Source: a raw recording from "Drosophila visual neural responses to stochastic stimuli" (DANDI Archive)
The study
The authors alter ion channel expression in single cell types of the fruit fly motion-detection circuit and ask how the timing of their signals relates to the speed tuning of the direction-selective T4 and T5 cells. Tm3 cells are excitatory medulla inputs to T4.

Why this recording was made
The collection measures neuron responses to visual stimuli in control and manipulated flies. Here a living female carries RNAi against the calcium channel cacophony in Tm3. Two-photon imaging (930 nm) of Tm3 in the optic lobe; the single grey panel shows the voltage indicator ArcLight, which dims slightly on depolarisation. Excerpt of raw frames 6651-7430 of 8498, four averaged per movie frame: 195 frames, 0-59.69 s, about 0.31 s apart, assuming the stated 13 Hz (the series header says 3 Hz, taken to be an error). Stimulus content and timing in the clip are not stored; scale unknown. Already motion-corrected, so black margins or jumps may appear; 1 px smoothing, fixed contrast, no bleaching correction, enlarged 2x, perhaps rotated or mirrored. Horizontal stripes or uniform flicker are probably stray stimulus light. Frame averaging hides fast signals, and voltage changes may be too small to see. No label names the layers.

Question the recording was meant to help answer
How does the Tm3 voltage signal behave over time during visual stimulation when cacophony is targeted, compared with control flies?

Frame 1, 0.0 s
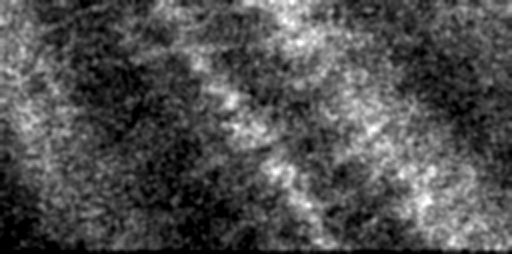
Tm3 neurons carry brightness-increase (ON) signals through the fly's medulla, and here their ArcLight-filled membranes form roughly parallel bands: a broad, bright band, a narrow, beaded one and a fainter, diffuse one, separated by dim neuropil. In other work, each Tm3 sends an axon down through the medulla to the lobula, with arbors in particular layers, including M1, M5 and M9-M10, where it meets T4 dendrites in M10. The bands are therefore probably arbor layers of many neighbouring columns, and the beads may be individual arbors or varicosities. Their order suggests that the narrow middle band is M5, but I cannot tell which outer band is which.

Normally, light increments reduce glutamate release from L1, relieving inhibition of Tm3; L5 input probably adds excitation. The sign inversion is not left to this one synapse: Tm3 keeps its ON responses when its own GluClα is knocked down, and GABAergic inhibition also contributes to the pathway's ON responses (PMC6845231). Tm3 depolarises and releases acetylcholine onto T4. Depolarisation should dim ArcLight slightly. Cacophony, a voltage-gated calcium channel, supports transmitter release and may also shape the voltage response, so its knockdown tests whether Tm3's timing depends on this conductance.

Tm3's layered arbors are in place, though without a control fly subtler effects of the knockdown cannot be judged. Brightness differences between bands mostly reflect how much indicator-bearing membrane each contains, and the fine grain is largely photon noise. One frame reveals neither resting voltage nor stimulus response, nor how well the RNAi worked.

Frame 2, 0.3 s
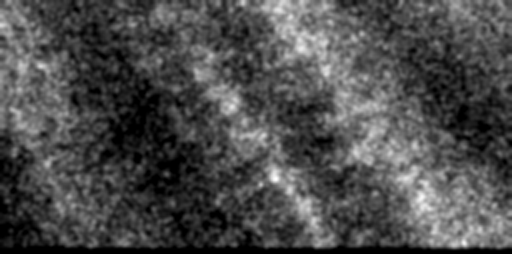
Tm3's membrane dims slightly across all three arbor layers at once, by about 3-5% in this third of a second. That is the direction depolarisation would push ArcLight, but the dim neuropil between the layers falls about as much and the brain is moving at the same moment: the corrected image is left about three pixels out of register and its edge has shifted. Movement is therefore the likelier cause.

The clump of Tm3 membrane midway along the narrow band looks dimmer and more diffuse, but its neighbours dim at least as much relative to their usual scatter, so nothing singles it out as a responding cell.

A real response could still be hidden. In other work, Tm3 responds transiently to light increments, within a few hundred milliseconds, and one averaged frame spans about that long. Neighbouring columns may also respond at different moments.

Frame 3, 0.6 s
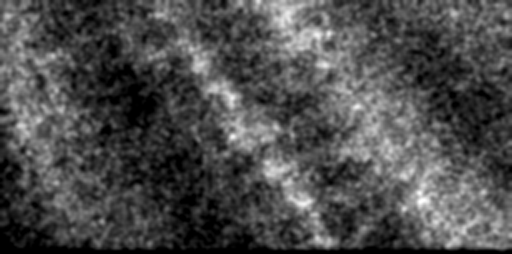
Tm3 again gives no voltage response that I can separate from noise and movement. The clump of membrane midway along the narrow arbor layer is distinct again, and its neighbours along that layer look fuller; the narrow layer as a whole regains about 7%. Taken alone, this brightening could be Tm3 repolarising or hyperpolarising, since ArcLight brightens as the membrane becomes more negative. However, it comes as the image settles back into register after the jump, which would sharpen and refill a thin row of arbors without any change in voltage.

The other layers add a weak argument. A Tm3 cell's arbors share one neurite, so a large, slow voltage change would probably reach several layers of a column together, yet the broad layer brightens by less than 1% and the diffuse one by about 2%. Local signals, or layers sampled from different cells, could still break that match. The quick reversal fits movement, and says nothing yet about cacophony's role in Tm3 timing.

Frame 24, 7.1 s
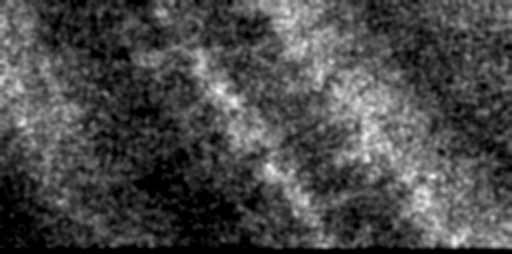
Tm3 shows no sustained voltage shift over these six and a half seconds, but the three arbor layers do rise and fall together by a few percent: up about 4% near 1.2 s and down about 4% at 6.8-7.1 s. The late dip is in the direction of depolarisation, yet it coincides with a movement of the brain and the neuropil between layers dims too, so movement is a sufficient explanation. A prolonged, strong depolarisation shared by many columns looks unlikely. Brief responses of a few percent, especially ones staggered from column to column, remain possible.

The main clumps along the narrow layer keep the same places, and their changing outlines are no larger than photon noise predicts. They are fixed concentrations of Tm3 membrane, probably individual arbors or varicosities. Thin streaks cross the dim neuropil on both sides of the narrow layer; faint in any one frame, they become a regular series when these seconds are averaged. Their orientation fits Tm3 neurites linking the arbor layers. The effect of cacophony knockdown remains unresolved.

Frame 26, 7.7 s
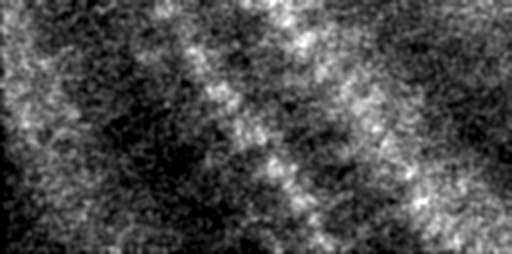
Tm3's layers recover most of the dip seen just before, from about 4% below their average to 1-2% below, as the motion-correction margin disappears and the brain settles. Recovery in step with the movement favours a mechanical cause over repolarisation, though it does not exclude a small voltage change.

Over these 0.6 s the narrow arbor layer looks more clearly split into four or five clumps, and the broad layer patchier. Depolarisation would dim ArcLight in the arbors without rearranging them. A change of depth is possible, but the local changes along the narrow layer are no larger than photon noise, so no refocusing need be invoked.

The clumps' fairly even spacing hints at the medulla's repeating columns. In electron-microscopy reconstructions, however, Tm3 cells are multicolumnar and cannot be assigned to single columns, with wide collaterals in M1 and M5 (PMC5435463), so one clump need not be one cell. Any voltage readout from a single clump could therefore mix several Tm3 cells, blurring the timing effect that cacophony knockdown is meant to reveal.

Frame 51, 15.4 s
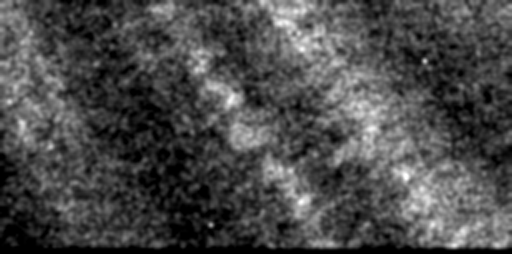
Tm3 shows no lasting voltage change over these eight seconds, but its three layers again share small swings: about 4% brighter at 12.0-12.3 s and nearly 4% dimmer now, the dip coinciding with another brain movement. Membrane voltage shared by many cells could do this, but movement or a change in excitation could too, because the neuropil between layers follows. Several clumps on the narrow layer look brighter near 10.2 s while the middle one does not, and the excess is gone by 12.9 s; these departures are within their ordinary scatter. With no common decline in the layers either, strong bleaching or lasting depolarisation looks unlikely.

What recurs is anatomy. The narrow layer's clumps stay in register, and the broad layer's patchiness comes and goes at the scale of photon noise. A tongue of Tm3 membrane extends from the broad layer toward the narrow one, just as it did in the opening seconds, so it is a fixed spur of arbor rather than growth. Thin streaks again span the gap between these layers at the same sites, as linking neurites should. None of this tests cacophony's effect on timing, which needs stimulus-aligned averages and control flies.

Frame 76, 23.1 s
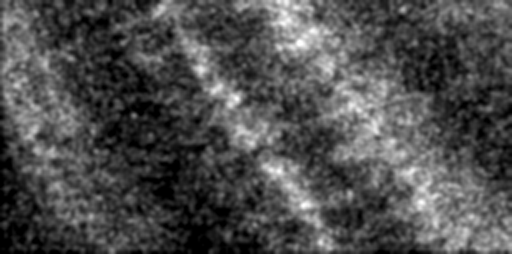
Tm3's three arbor layers sit about 1% below their average through these eight seconds and dip together by about 4% at 19.7-20.0 s and 21.5 s. Both dips fall during brain movements, and each lasts well under a second, so there is again no sign of a lasting depolarisation shared across columns, and brief ones cannot be told from movement.

The narrow layer seems to change back and forth between separate clumps (15.4 and 19.1 s) and a thinner, nearly continuous strand (16.6 s and now). Averaged over the interval it is both: compact beads joined by thinner membrane along the lower half, with a clear narrowing after the middle clump. The apparent switching is therefore mostly photon noise acting on a fixed structure, not remodelling. The thinner membrane between beads suggests that neighbouring Tm3 arbors adjoin or overlap there. The tongue from the broad layer also recurs, supporting its reading as fixed branches.

Because movement dims the layers by amounts similar to an ArcLight response, it could mimic or mask one; any effect of cacophony knockdown remains untested here.

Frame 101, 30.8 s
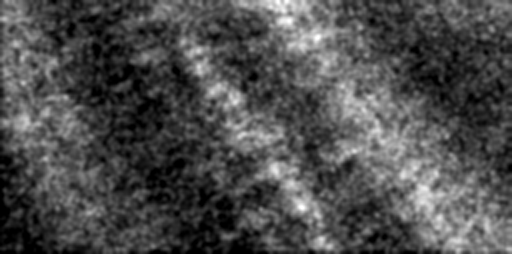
Tm3's layers make their largest shared dip so far, 3-5% below average from 29.2 to 29.8 s and recovered by 30.2 s, after a smaller one at 26.8-27.1 s. A brief depolarisation common to many columns would look like this. But both dips overlap brain movements, and the neuropil between the layers falls by a similar fraction, so I cannot assign them to voltage. The deeper dip is already under way one frame before the margin shows, which leaves a small opening for a real response.

The middle clump of the narrow layer looks softer and wider than its neighbours. It has been the dimmer, looser clump in almost every frame, so this is probably anatomy, such as a spray of finer Tm3 branches, rather than a response. The passage from separate clumps (25.5-27.1 s) to a strand (28.3-29.5 s) and partly back is no more than noise produces on fixed beads. The narrowing beyond the middle clump and the tongue from the broad layer both recur, as fixed arbors should.

If the stimulus was stochastic, as the collection's title suggests, neighbouring columns would probably depolarise at different moments, so even normal Tm3 responses could cancel across a layer. Only averaging each arbor's signal against the stimulus could recover their timing.

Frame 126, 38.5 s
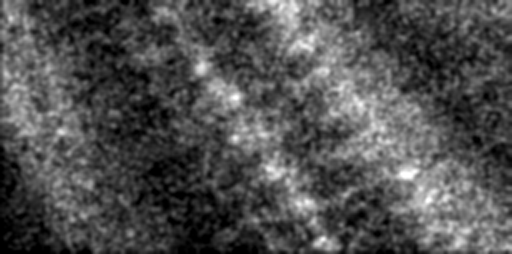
Tm3's three layers brighten together by 5-6% for about a second from 32.3 s, then fall to about 3% below average at 34.8 s. Shared hyperpolarisation followed by depolarisation would have these signs, but the dim neuropil between layers brightens by nearly the same fraction, so a change in excitation or in the position of the whole brain explains it equally well. No new level persists, so a lasting depolarisation shared across columns still looks unlikely.

A compact spot on the broad layer, on the edge facing the narrow layer, is now conspicuously bright. It was at its ordinary level 0.3 s earlier, and averages show a bright varicosity at that site throughout. An excess of this size appears somewhere in the layers in a fair number of frames, so photon noise on a fixed varicosity fits better than a local hyperpolarisation. The narrow layer's passage from a more continuous strand (32.0-34.5 s) to separate clumps now is likewise within noise.

The motion-correction margin returns about every 2.7 s here, so the brain keeps moving with some regularity, perhaps because the fly's muscles or haemolymph pumping tug on it. That makes single-frame brightness a poor guide to Tm3 voltage, and cacophony's effect on timing remains unresolved.

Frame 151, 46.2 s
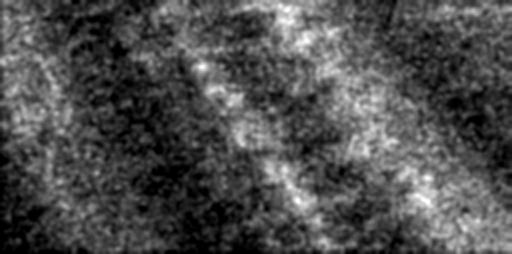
Tm3 still shows no voltage change that persists. Its layers are about 4% brighter together at 39.1 s and about 3% dimmer at 42.2 s, the dip again during a brain movement, and they return to their usual level each time.

The conspicuous spot on the broad layer's inner edge is already gone at 38.8 s, so it lasted no more than one frame. The site stays a moderately bright varicosity, close to its average at 42.5 s, and the neighbouring spot that looks brighter at 43.7-46.2 s is one that is always the brighter of the two. Fixed varicosities plus photon noise account for both, without a local hyperpolarisation or a drift through focus.

The narrow layer's upper half seems to merge into a strand (43.7 s) and separate again into clumps, but its average form does not change. The narrowing beyond the middle clump persists in every frame, so it is probably a real gap between groups of arbors. These stable sites could serve as regions for stimulus-aligned averaging, but cacophony's effect on timing cannot be read here.

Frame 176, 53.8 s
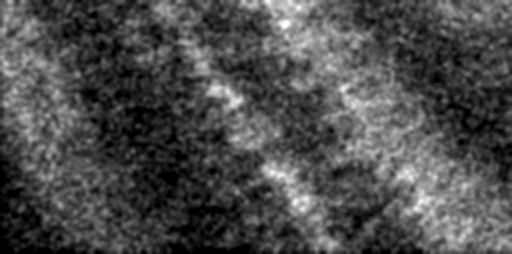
Tm3's layers swing quickly near the end of this interval, from nearly 4% below average at 50.5 s to about 5% above at 51.1 s, all three together, and then drift back. Depolarisation followed by rebound hyperpolarisation could look like this, but the swing is shared across the field and nothing ties it to a stimulus. No new level is held, so a lasting depolarisation shared across columns remains unlikely.

The middle clump on the narrow layer is dimmer and more diffuse than its neighbours now, at about 0.7 of their brightness against a usual 0.75, so it is only slightly below its normal state. A depolarisation confined to this site would have to last all the time. Its softness is therefore anatomical, probably a looser spray of Tm3 branches. The gap beyond it persists, and the next arbors' apparent alternation between strand (47.4, 51.4 s) and clumps (49.8 s, now) stays within noise.

A faint streak now crosses the dim neuropil between the lower narrow and broad layers. It stands out clearly when these seconds are averaged, beside several parallel ones, as expected of Tm3 neurites linking the layers. Cacophony's effect on timing remains untested.

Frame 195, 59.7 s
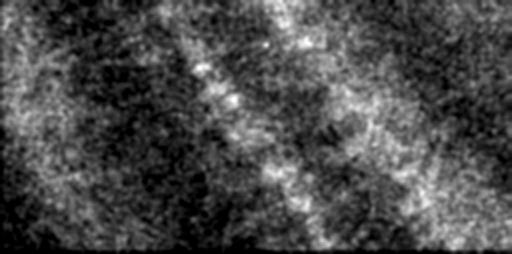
Tm3 ends the minute as it began: each layer's last ten seconds match its first ten to within 2%, so neither a lasting depolarisation shared across columns nor strong bleaching is evident. One more shared dip, about 4% at 55.1 s, passes within a frame or two.

No regular response emerges over the minute either. In two other cacophony-knockdown flies from this collection, Tm3 membrane dims every 10 s, by up to about 8% of its brightness, falling within about a second and recovering over several. A shared rhythm of that kind even half as large would stand out here, and it does not.

The middle clump on the narrow layer stays softer than its neighbours, supporting the idea that it is a looser spray of Tm3 branches, and the gap beyond it persists. The short row of beads before it at 59.7 s is the same row seen in averages throughout. Two bright spots within the broad layer at 54.8 s are not sustained at 55.7 s, so noise explains them better than hyperpolarisation. The notched edge beside the tongue is also no change in its average outline.

Cacophony's role remains untested: knockdown could slow, shrink or spare Tm3's responses, and each possibility fits this record without stimulus timing and matched control flies.

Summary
Tm3 neurons carry ON signals through the medulla. In other work, light increments reduce glutamate release from L1, relieving Tm3 of inhibition, although several synapses share this sign inversion (PMC6845231); Tm3 depolarises and its acetylcholine excites T4. Cacophony supports transmitter release and may also shape Tm3's own voltage.

Here, ArcLight-filled Tm3 membrane forms three arbor layers (broad, narrow and beaded, and diffuse) joined by thin neurites. They keep their places and end within 2% of their starting brightness, so a lasting depolarisation shared by many columns is unlikely and strong bleaching is not evident.

The layers do share brief swings of 3-6%, such as dips at 6.8-7.1 s and 29.2-29.8 s and a rise at 32.3-32.9 s. Dips tend to accompany movements of the brain, which recur about every 2.5 s, and the dim neuropil swings too, so movement or excitation may cause them. Changes in single clumps and spots, including the bright spot at 38.5 s that lasted one frame, are no larger than photon noise. Averages over successive eight-second stretches show the same anatomy throughout.

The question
This movie does not answer the question. It shows no Tm3 voltage change that can be separated from noise and movement. It does exclude one thing: in two other knockdown flies Tm3 membrane dims every 10 s, by up to about 8% and without the image shifting, probably a response to a repeating stimulus; a shared rhythm half as large as the bigger one would have been detected here and was not. That difference could lie in the stimulus section, the columns imaged, signal quality or the fly, so it is not evidence about cacophony. It does suggest that Tm3 can still respond when cacophony is targeted. Control flies in the collection did not settle the comparison: their planes differ, and only one of three showed large dips, unevenly spaced and accompanied by movement. Each movie frame averages about 0.3 s, similar to Tm3's transient responses, and neighbouring columns may respond at different moments and cancel. Stimulus timing and a measure of knockdown are missing. Unaveraged arbor signals aligned to the stimulus, compared between genotypes, are needed.

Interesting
1. Tm3 membrane in two other knockdown flies dims on a 10 s cycle, falling within about a second and recovering over several, while this fly's does not. I am confident of the cycle, less that it is visually driven, since the stimulus is not stored. Aligning all flies to the stimulus record, at the same protocol stage, would test this.

2. Narrow-layer arbors keep a gap beyond the middle clump in every frame, and that clump is dimmer than its neighbours in almost every one (about 0.75 of their brightness). I am confident both are fixed, unsure of their cause: a boundary between groups of Tm3 cells, a looser spray of branches, or uneven indicator expression. Sparse multicolour labelling and a depth stack, in control and knockdown flies, would test this.

3. Parallel thin streaks cross both dim zones at fixed sites, and a tongue of Tm3 membrane extends from the broad layer from the start. The streaks are almost certainly Tm3 neurites joining the layers, the route by which voltage would pass between them. Fast imaging of two layers of one sparsely labelled cell would show how voltage travels along them, and whether cacophony matters.

